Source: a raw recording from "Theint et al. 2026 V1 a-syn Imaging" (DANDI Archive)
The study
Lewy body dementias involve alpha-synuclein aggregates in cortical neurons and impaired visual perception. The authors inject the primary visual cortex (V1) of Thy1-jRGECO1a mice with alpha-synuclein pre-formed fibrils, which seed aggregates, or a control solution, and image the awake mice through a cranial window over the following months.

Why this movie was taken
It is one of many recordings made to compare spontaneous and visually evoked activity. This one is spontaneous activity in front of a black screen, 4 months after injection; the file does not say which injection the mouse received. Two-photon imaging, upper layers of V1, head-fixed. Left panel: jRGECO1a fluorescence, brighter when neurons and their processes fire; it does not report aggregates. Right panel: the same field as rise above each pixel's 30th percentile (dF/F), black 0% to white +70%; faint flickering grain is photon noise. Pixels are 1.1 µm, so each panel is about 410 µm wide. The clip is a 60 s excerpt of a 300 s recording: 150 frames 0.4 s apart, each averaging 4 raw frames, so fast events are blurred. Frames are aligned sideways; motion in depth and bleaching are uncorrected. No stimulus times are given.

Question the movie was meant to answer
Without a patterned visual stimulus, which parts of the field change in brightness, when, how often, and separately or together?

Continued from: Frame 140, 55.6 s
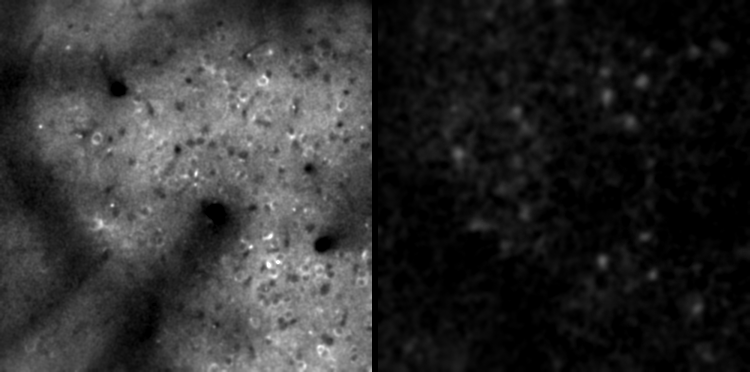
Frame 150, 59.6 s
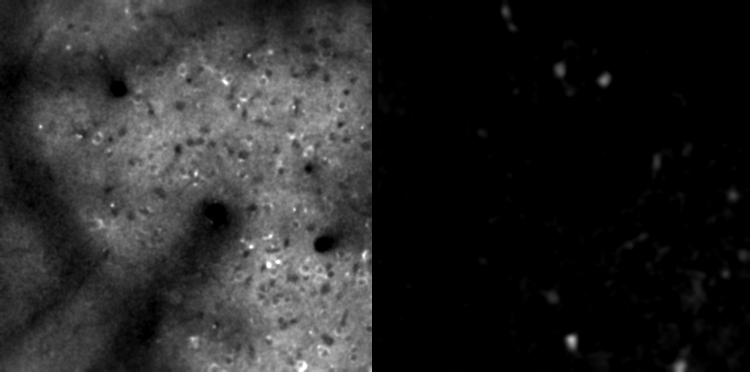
Cortical firing passes between local groups and single cells as the clip ends, while the background swings quickly. At 56.4 s several lower-right somata rise with the neuropil around them, which stands about 9% above baseline there, a plausible sign of shared local input. The neuron between the two lower vessels and one farther below the right-hand vessel outlast that lift to 56.8 s but fade by 57.6 s, when three upper-right somata lead.

Neuropil is raised by 5-7% at 57.6-58.0 s, falls to 5% below baseline at 58.4 s, is back at +6% within 0.4 s at 58.8 s and is low again at 59.2-59.6 s. Most outlines stay as similar as usual through these swings, although a faint upper-right ring appears at 58.4 s. Rapid changes in shared input are therefore a better explanation than a large depth shift, with movement perhaps contributing. The soma bright beside the small right-hand vessel at 58.8 s and the two upper-field somata at 59.6 s come with newly clear cell bodies, mixing firing with refocusing.

Over the minute, single-cell bouts with changing membership are the commonest activity. They are not independent, though: more somata are active when neuropil is high (about five sites on average) than when it is low (about one).

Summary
Excitatory neurons in upper-layer V1 report recent spiking through jRGECO1a, while the neuropil sums calcium in many dendrites and axons. With only a black screen, recurrent circuits, thalamic input and arousal probably drive them. Most bouts lasted a second or less (median about 0.8 s), and membership changed constantly. The neuron beside the left vessel shadow fired near 2.4, 4.4-5.2, 7.2, 10.0-10.8 and 25.2 s, then for about 2 s from 37.2 s. The lower-left corner neuron fired repeatedly from 34 to 44 s, including a bout of about 2 s from 41.6 s. Groups rose together at 5.2, 7.2, 20.4, 34.0 and 38.4-38.8 s and mostly dispersed within about 1-2 s, with members peaking at different times.

Neuropil swung across the whole field, from 13% below baseline to 14% above. It rose most at 20.4, 28.4-29.2 and 34.0 s and sank at 16.4, 32.0, 43.6-44.0, 46.0, 50.0 and 58.4 s. Tiny inert bright points kept their brightness through these swings, so changing light or absorption by blood is unlikely, and the swings did not track changes in cell outlines overall. They are therefore probably mostly calcium in fine processes under shared drive. Real depth shifts did occur, near 11-12, 16.4-17.2, 28.0-30.0 and 46.0-46.4 s, and they affect which somata appear. Swings of similar size occur in other clips of this mouse and in another mouse, and injection effects cannot be judged here.

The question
The movie answers much of this. Scattered somata across the upper and right fields, with a few at left, change most, sometimes with short processes. Sixty-three sites gave about 190 transients, roughly three per minute each: over half had only one or two, while the busiest had nine. They brighten separately or in loosely timed groups. Their overlap exceeds that expected if each kept its own independent timing, and the number active follows the neuropil (correlation about 0.6): about one in the lows, five in the highs. This remains in frames without depth shifts. The clearest single-cell cases are the neuron below the right-hand vessel (12.0 s), the one beside the left vessel shadow (10.0-10.8, 25.2, 37.2-38.8 s), the lower-left corner neuron (41.6-43.6 s) and the handoffs at 19.2-20.4 s. Neuropil changes every few seconds. Exact rates stay approximate because depth shifts move some cells in and out of view, and whether arousal or local circuits pace the swings is unresolved.

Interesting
1. The brain may return repeatedly to particular depths. Cell outlines at 59.6 s match those at 0.0 s far better than frames that far apart usually do, while those at 38.4 s differ from both. Behaviour-linked brain displacement, known in awake two-photon imaging (PMC7318612), could explain this (moderately sure). Matching frames to a depth stack and tracking movement and pupil would test it.

2. Neighbouring somata swap activity at 2.4-3.6, 12.4-12.8, 32.8-33.6 and perhaps 45.6-48.0 s. Local inhibition or different inputs could separate their firing, but refocusing is also plausible (low confidence). Fast multi-plane imaging with a calcium-insensitive marker would separate these.

3. Several tiny bright spots, such as the one near the left edge, hold their brightness to within about 10% while the neuropil around them swings. They could be sensor in lysosomes, known for jRGECO1a and for Thy1-jRGECO1a mice (PMC4846379, PMC6181368), or lipofuscin (fairly sure they are not ordinary firing). Spectral imaging and LAMP1 staining would identify them; comparing fibril and control mice would test any link to pathology.

